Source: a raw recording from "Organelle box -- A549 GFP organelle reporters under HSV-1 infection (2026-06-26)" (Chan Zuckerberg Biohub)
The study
Live A549 human lung adenocarcinoma cells, each well carrying one GFP-tagged organelle marker, are left uninfected or infected with mCherry-tagged herpes simplex virus 1 (HSV-1) at MOI 3 and imaged on a spinning-disk confocal.

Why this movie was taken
It is one of 32 infected fields (wells B1, C1) with this marker, alongside 9 uninfected fields (well A1); fields of one well may overlap and are not independent replicates. It was not chosen for what it shows. Four panels show one field: top left, GFP-tagged NPM1 (nucleolus marker), maximum projection that may not span the cells' whole depth; top right, label-free phase, one plane; bottom left, the virus's mCherry, which fills infected cells, one plane; bottom right, Hoechst (DNA), one plane. Seven frames at 0, 3, 6, 9, 12, 15 and 18 h after virus was added; 0.352 µm per pixel. Fluorescence is reduced in size, at gamma 0.7 and fixed contrast; the brightest parts can saturate. Bleaching, drift and focus are uncorrected. Cells can move, divide or detach unseen between frames.

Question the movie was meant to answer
Do the NPM1 signal, the DNA stain, the viral mCherry and cell shape change over 18 h after HSV-1 is added, and if so when and in which cells?

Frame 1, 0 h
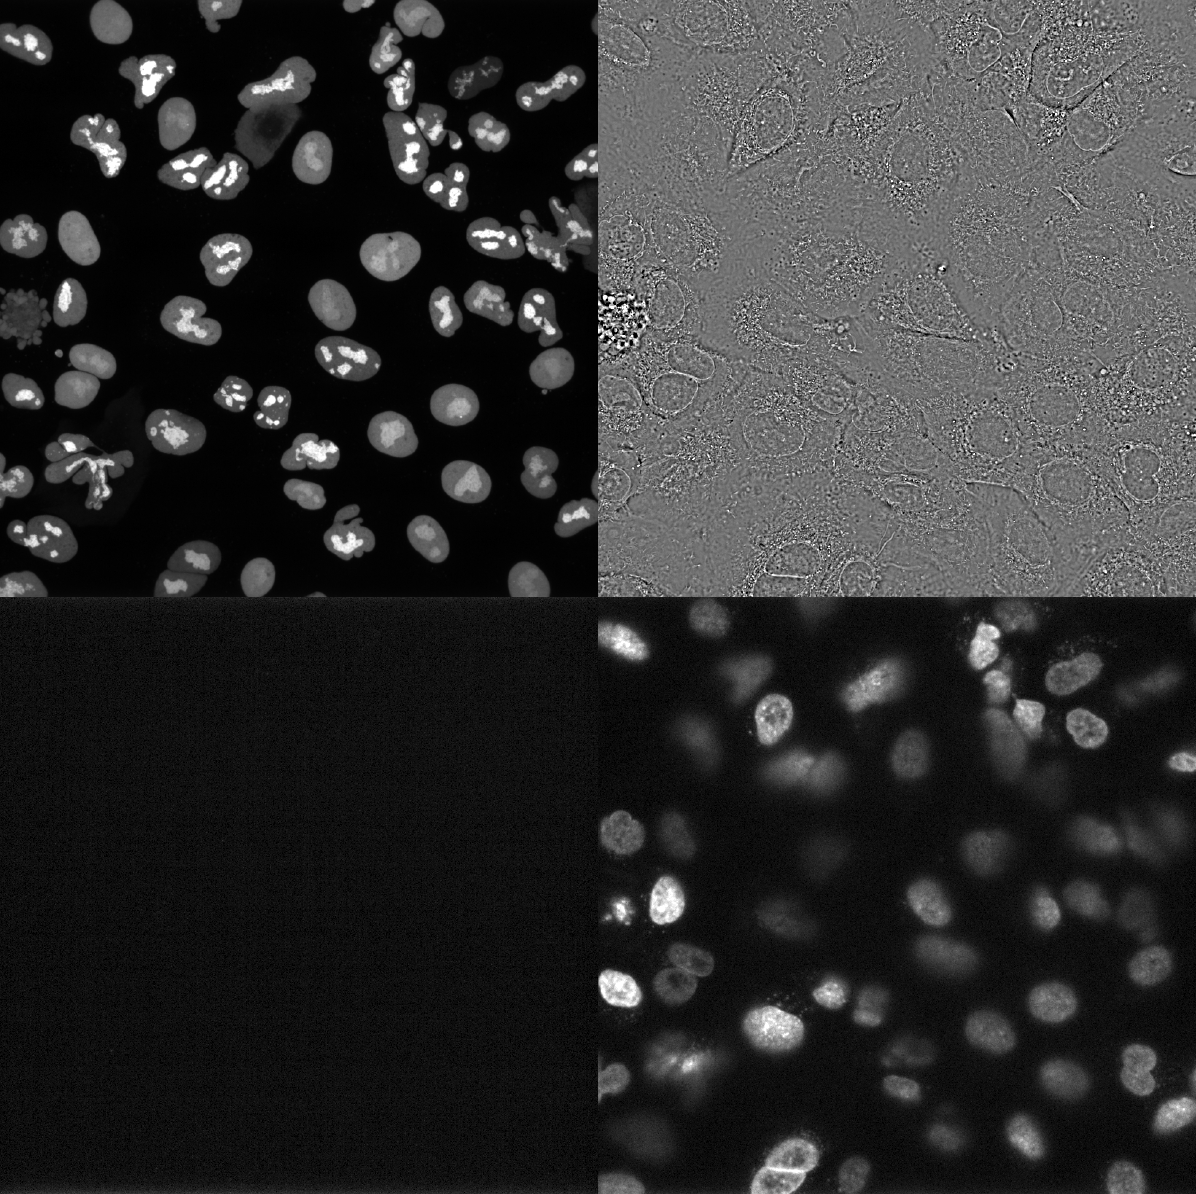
NPM1 is an abundant, mobile nucleolar protein. It concentrates in the granular component, where ribosomal subunits are assembled, and exchanges with the nucleoplasm, so its distribution reports nucleolar organisation. HSV-1 delivers its DNA to the nucleus, then transcribes and replicates it there in compartments that displace host chromatin. In other work, HSV-1 redistributes NPM1 (B23) with the help of the viral protein UL24 [PMC3019417]. The experiment asks whether that happens here, and whether it follows viral gene expression, reported by mCherry.

At 0 h the virus has had no time to express its genes, and no cell shows mCherry above background. The A549 cells are spread and flat in phase, with mostly intact nuclei. The starting population is already mixed: most nuclei hold NPM1 in bright, irregular nucleoli, while others carry it largely through the nucleoplasm with only faint nucleoli, probably through differing expression or nucleolar state. In the upper field, one cell has NPM1 through its cytoplasm around a darker centre, so neither diffuse nor whole-cell NPM1 is by itself a sign of infection. Several nuclei are lobed or strongly misshapen, also before any viral effect. One small neighbouring pair with several compact nucleoli may be recent daughters. At the left edge, a rounded, blebbing cell has NPM1 spread into its blebs and clumped DNA, so it may be dying or in late mitosis.

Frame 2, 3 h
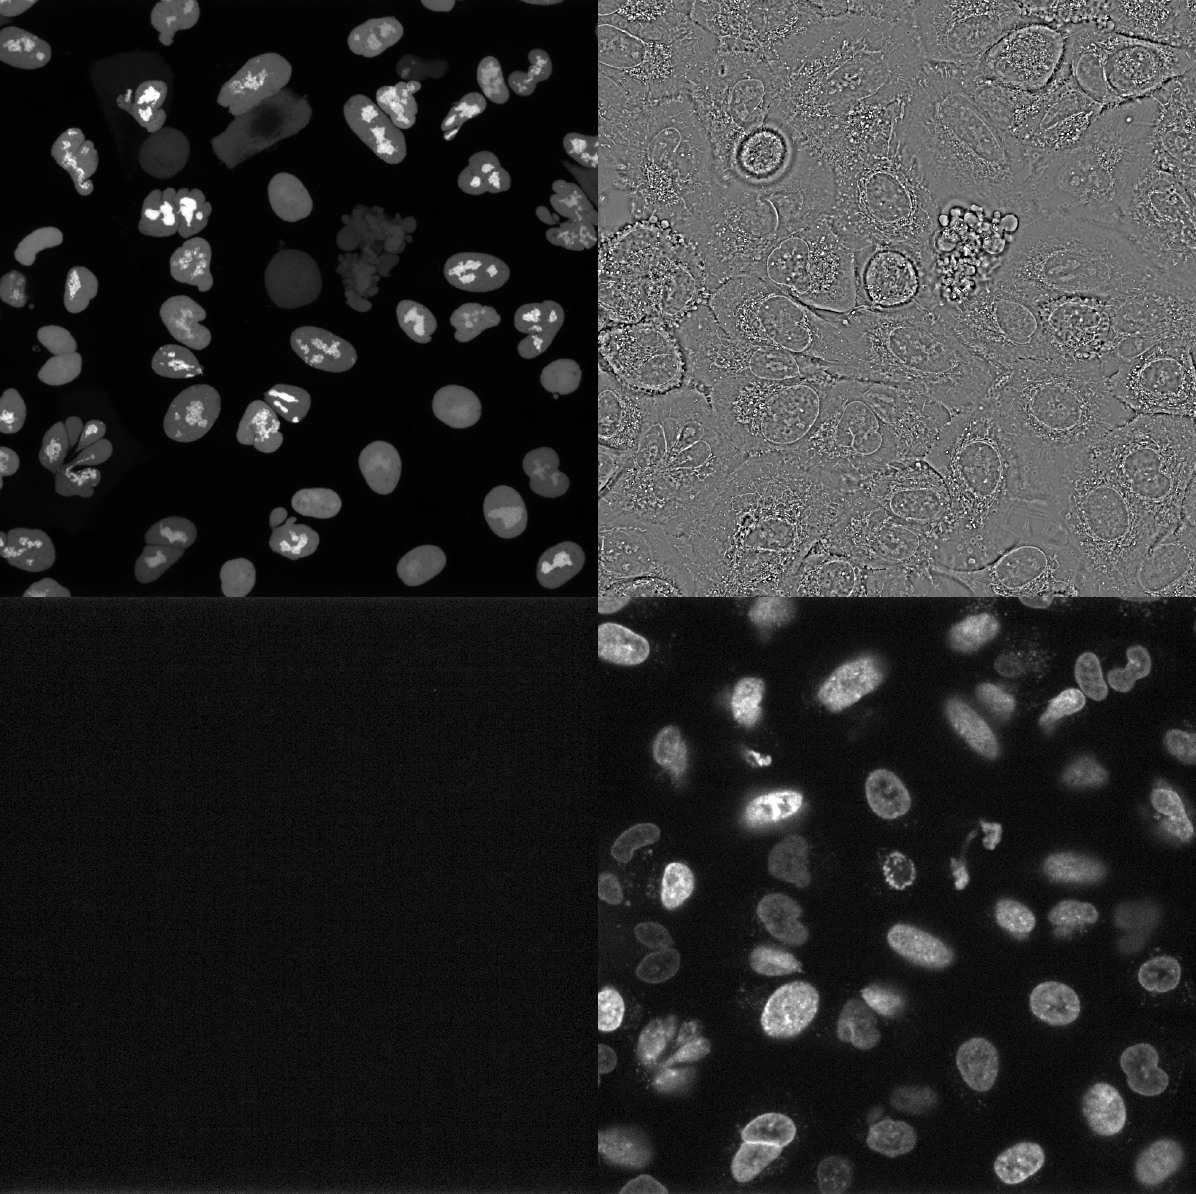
Viral expression is still undetectable at 3 h, with no mCherry above background. Entry and early transcription could already be underway, since a fluorescent reporter needs time to accumulate and mature.

Many nucleoli have nonetheless loosened. Several compact NPM1 bodies, including those in the large oval nucleus near the centre, are dimmer and more broken up, and the typical nucleolar peak has fallen by about a fifth. Nucleoli in two uninfected fields dim by less than a twentieth over the same interval, so an early effect of infection is more likely than general imaging stress. The nucleoplasm does not brighten measurably, so where the lost NPM1 goes is unclear. Some nuclei, such as a close, lobed pair, stay bright and compact.

Two cells have rounded up with NPM1 spread evenly through them: one has a ring of condensed chromosomes, the other a compact bar of DNA, fitting prometaphase and metaphase. Here dispersal reflects nuclear-envelope and nucleolar breakdown in mitosis. Beside the first, a violently blebbing cell holds two condensed DNA masses joined by a strand. Uninfected cells also bleb in late mitosis, so this is probably a division held up by a chromatin bridge, though apoptosis is possible. The probable daughters seen at 0 h appear to have moved apart, each keeping compact nucleoli.

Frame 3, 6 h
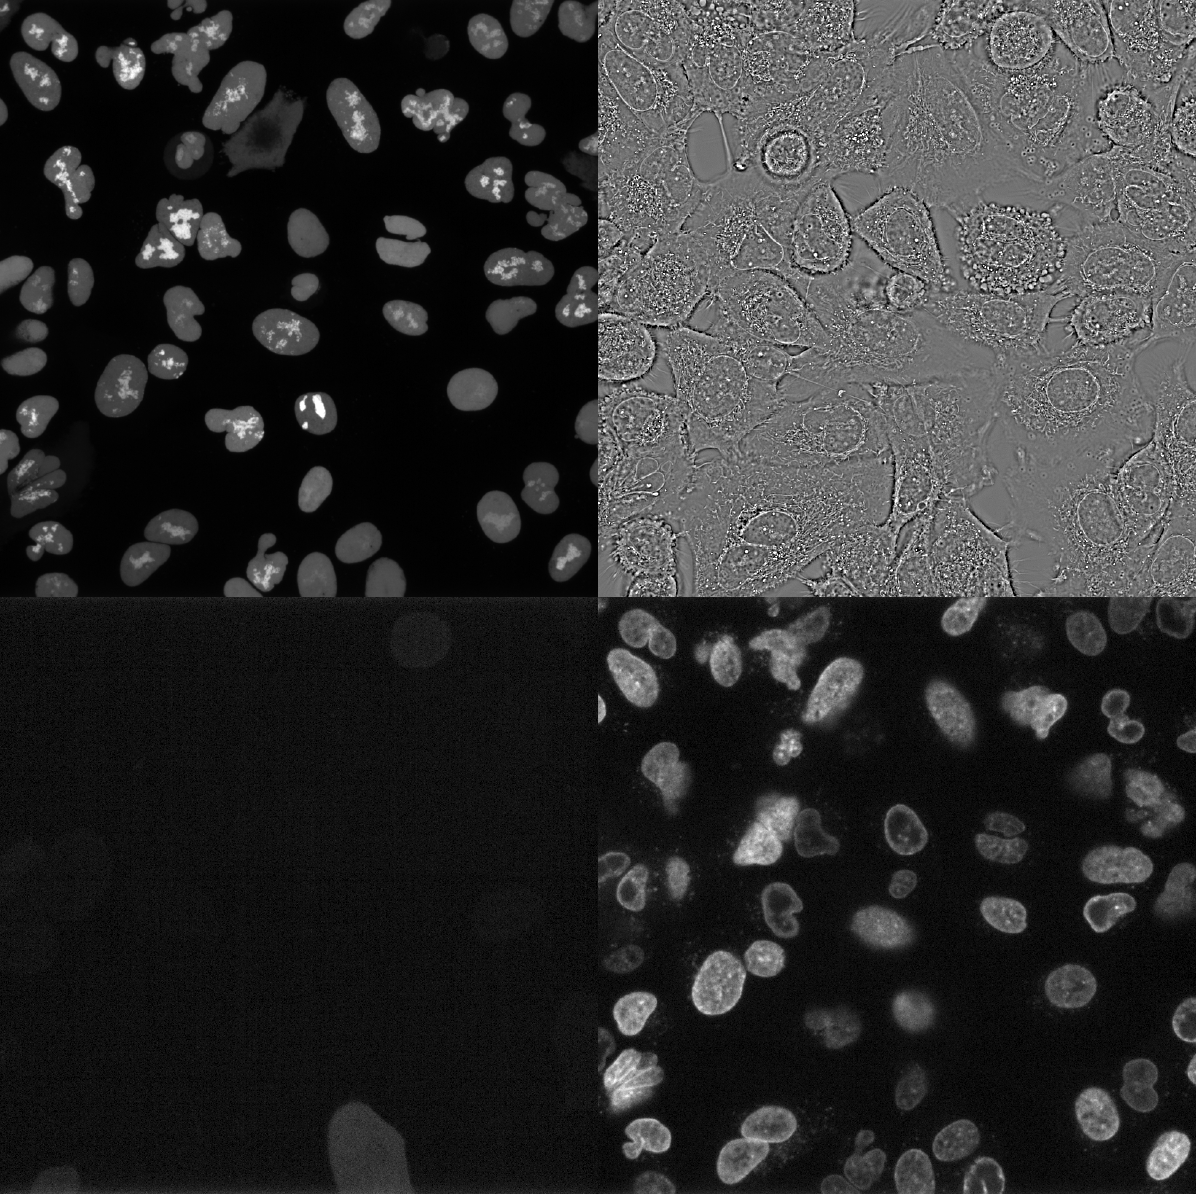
Viral gene expression has now become detectable, but unevenly. mCherry is clearest in a cell at the lower edge, weaker in a rounded cell at the upper edge and one in the lower-left corner, and barely above background in a few others. Delivery and the pace of infection probably differ between cells.

Several nuclei now hold their DNA as a thin rim around a dim interior, including the lower mCherry-positive cell and a faintly positive one at right. This fits viral replication compartments pushing host chromatin outward, as seen by labelling them in other cells [PMC6832731], though no viral DNA is labelled here. NPM1 is mostly diffuse in these nuclei, but one rimmed nucleus above centre had diffuse NPM1 at 3 h and shows no clear mCherry. Other nuclei keep bright, compact nucleoli.

Gaps and retraction fibres between cells suggest weakening adhesion. The probable metaphase cell remains round, with NPM1 regathered around lobed DNA and no clear daughters, suggesting mitotic slippage or early death. Where the blebbing cell with two DNA masses lay, a blebbing cell now holds two closely apposed nuclei with diffuse NPM1. It has probably left mitosis without separating, which favours failed division over apoptosis.

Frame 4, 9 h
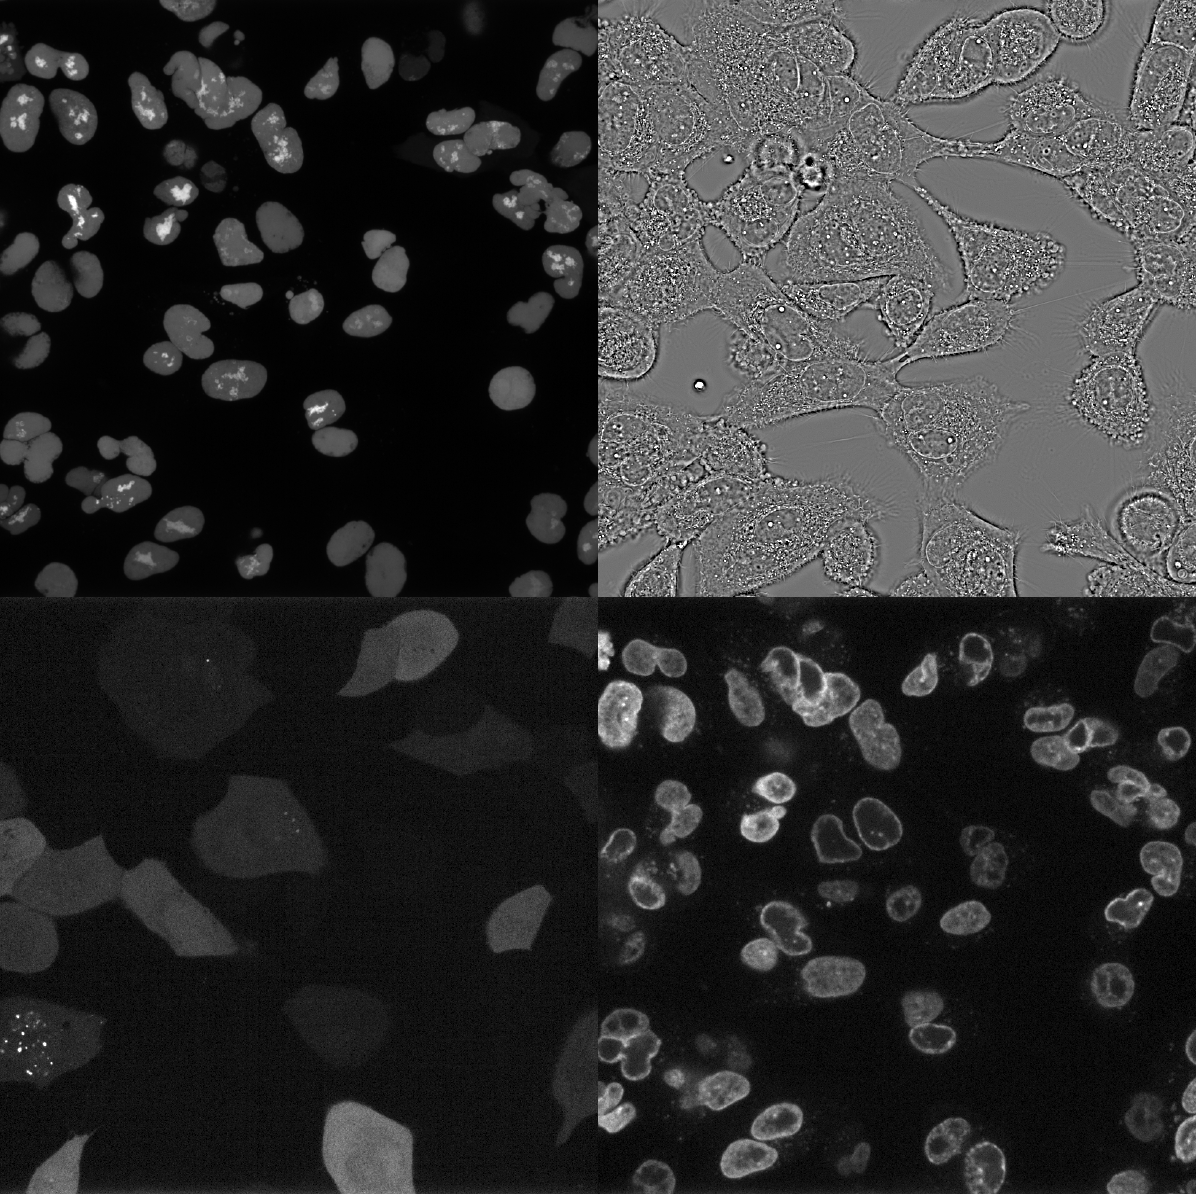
Viral gene expression is now widespread: nearly half the nuclei lie in mCherry-positive areas. Chromatin rearrangement can precede detectable mCherry. The rimmed nucleus above centre and its notched neighbour, both hollow at 6 h without clear mCherry, now lie in an mCherry-positive area. The round nucleus at lower right has its DNA pushed into a rim and internal strands, still without clear mCherry. Other nuclei have become similarly hollow, fitting growing replication compartments.

Cells also appear to be fusing. The rimmed nucleus and its notched neighbour sat in two separately outlined cells at 6 h and now share one broad, evenly mCherry-filled cell. Below centre, a nucleus with a bright nucleolus and a diffuse one, well apart at 6 h, now lie side by side in one weakly positive cell. Viral fusion proteins on the cell surface probably drive this, though membranes are not labelled.

NPM1 is largely nucleoplasmic in most mCherry-positive cells, while most negative cells keep nucleoli. This association fits viral disruption of nucleoli, although some nuclei were diffuse from the start. One positive cell at lower left contains bright mCherry puncta, perhaps protein aggregates or vesicles.

Cells have pulled back and narrowed, opening wide gaps with retraction fibres, so adhesion has weakened beyond the visibly positive cells. The rounded cell suspected of mitotic failure has apparently broken into faint remnants, favouring death.

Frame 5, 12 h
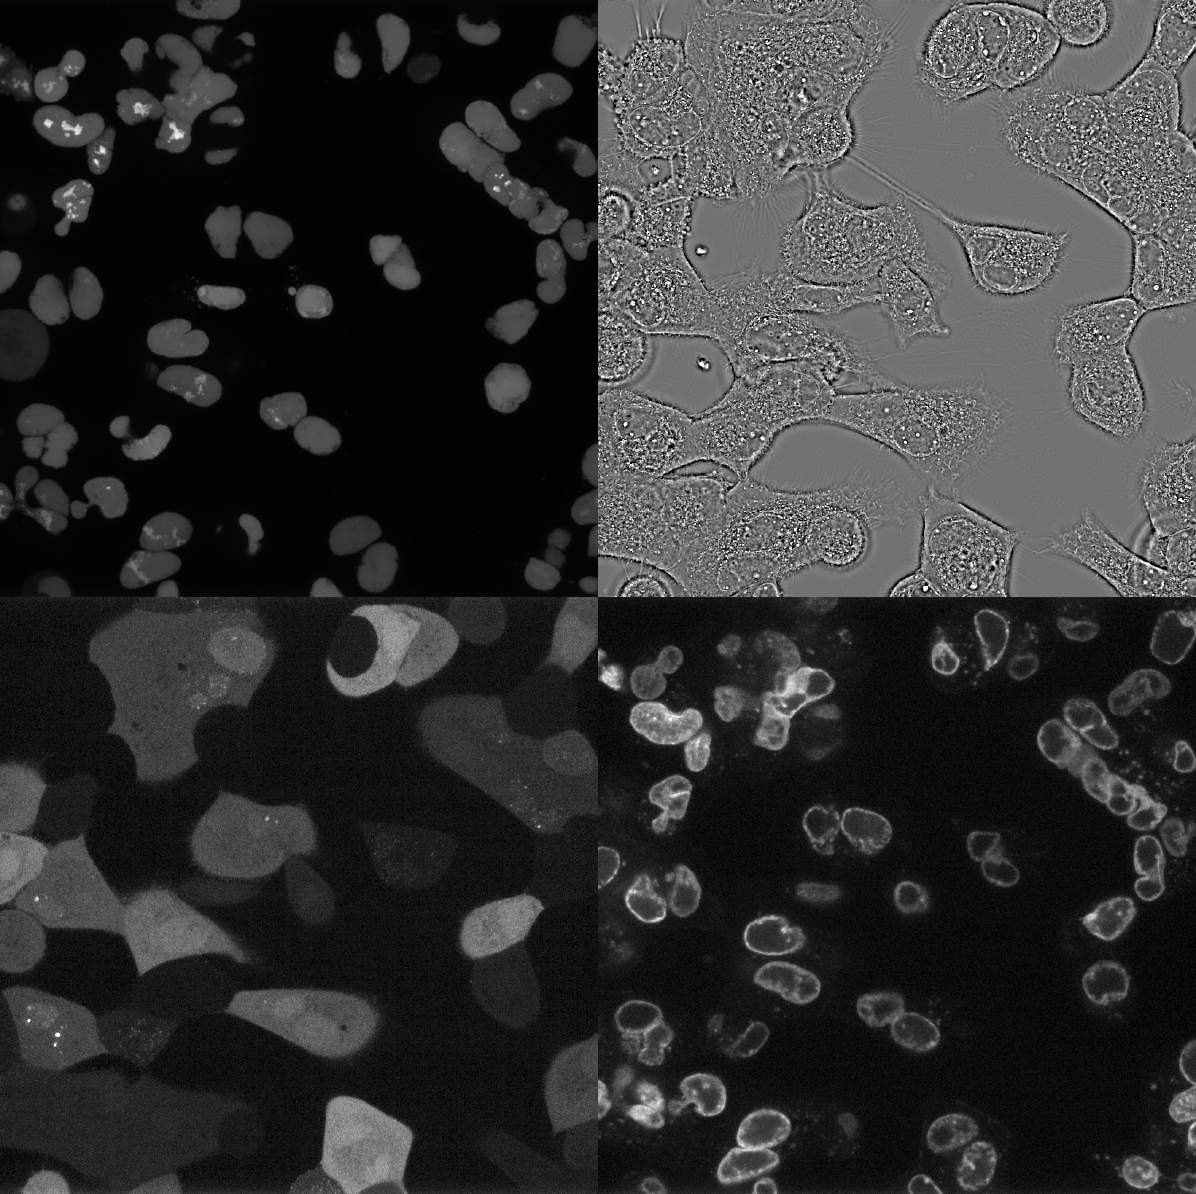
Infection has moved deeper into the population: about nine in ten nuclei now lie in cells with mCherry above background, and nucleolar dispersal is easier to link to it. Most mCherry-positive cells are brighter, and many cells that were negative at 9 h are now weakly positive. The round nucleus at lower right, hollow before any clear signal, now lies in a faintly positive cell, again placing chromatin rearrangement before detectable reporter. In the paired nuclei below centre, a bright nucleolus has faded to small fragments as mCherry rose. The lower-left pair retains nucleolar pieces inside hollow nuclei, so NPM1 release is probably gradual. By contrast, an elongated upper-left nucleus in an mCherry-negative area keeps bright nucleoli and DNA throughout its interior.

NPM1 has now left the nucleus in one infected cell. The rounded cell at the left edge was already round at 6 and 9 h, when NPM1 was confined to its two nuclei; now NPM1 fills the cell evenly as mCherry rises. Loss of the nuclear barrier is more likely than mitosis, though its DNA is too faint in this plane to exclude mitosis. At the upper edge, a bright cell curves around an mCherry-free body holding a nucleus, perhaps an engulfed or overlapping cell. Further retraction and clustering fit continued loss of adhesion.

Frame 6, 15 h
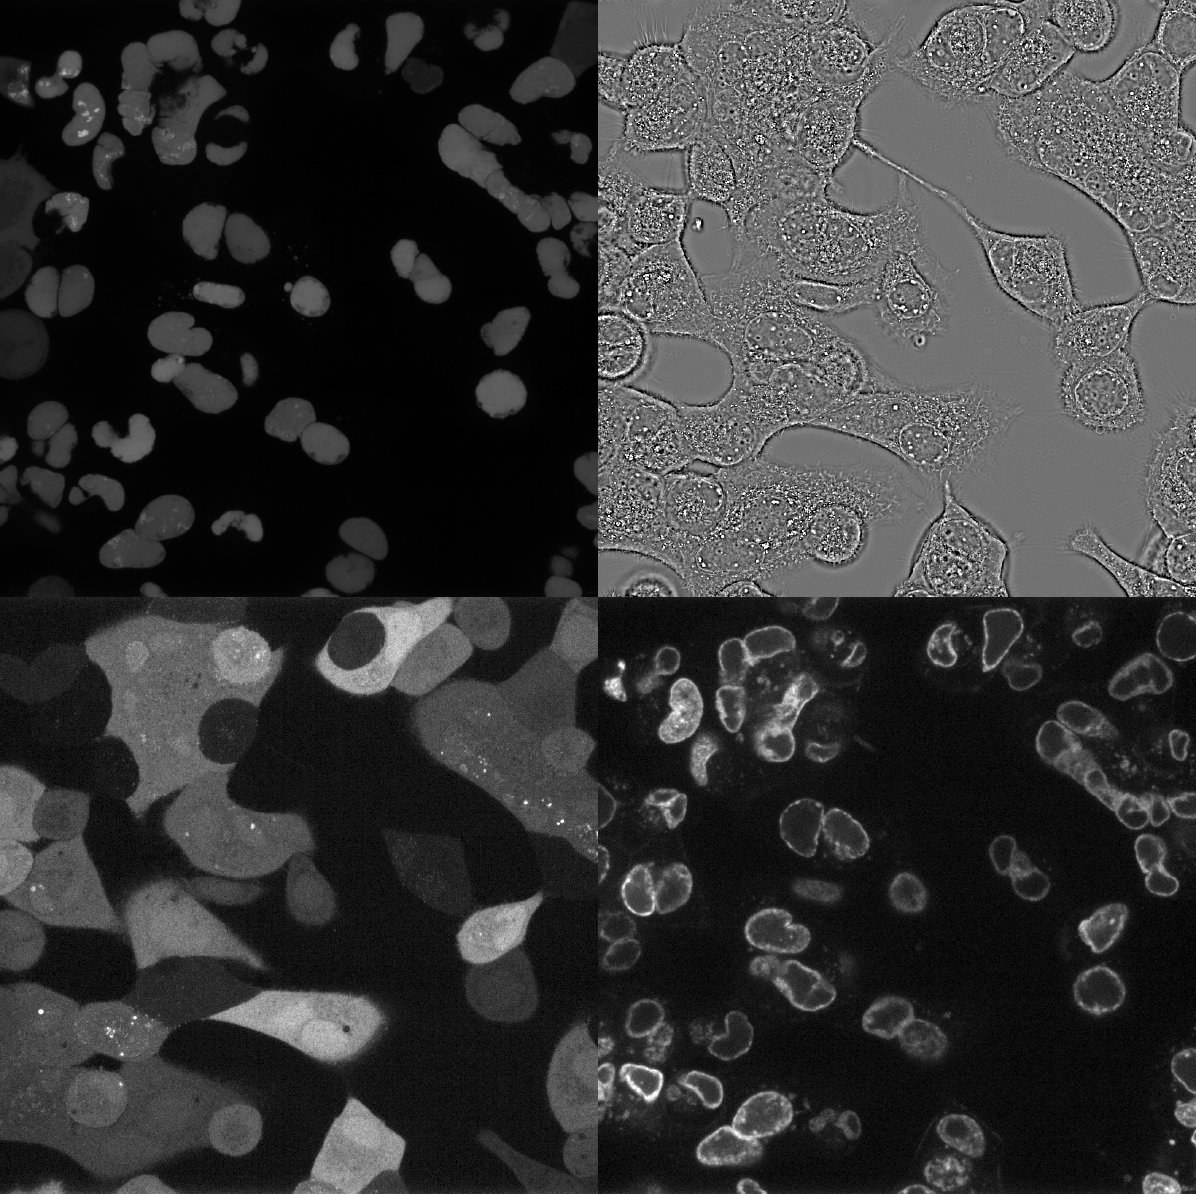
Viral expression now reaches virtually every cell, and nucleolar dispersal is nearly complete. The paired-nuclei cell below centre is markedly brighter. The right-hand chain of nuclei and much of the upper-left cluster have lost their bright nucleoli as NPM1 became diffuse. The exception remains the elongated upper-left nucleus in an mCherry-poor area, with DNA throughout and dimmer nucleoli.

NPM1 now leaves the nucleus in more cells. In the upper-right corner cell and in a rounded, bright cell at the left edge it was nuclear at 12 h but now fills the cell dimly, around DNA rims that persist. The first left-edge rounded cell still has NPM1 throughout, and two DNA rings now visible there argue against mitosis. Nuclear barriers are probably leaking.

At lower left, the sharp mCherry step between a bright cell and its large neighbour has almost gone: the neighbour has roughly doubled to nearly the same level, while the bright cell has changed little. Fusion with cytoplasmic mixing could explain this, as could new expression. Rounded cells, one mCherry-poor, lie against or within the upper-left sheet.

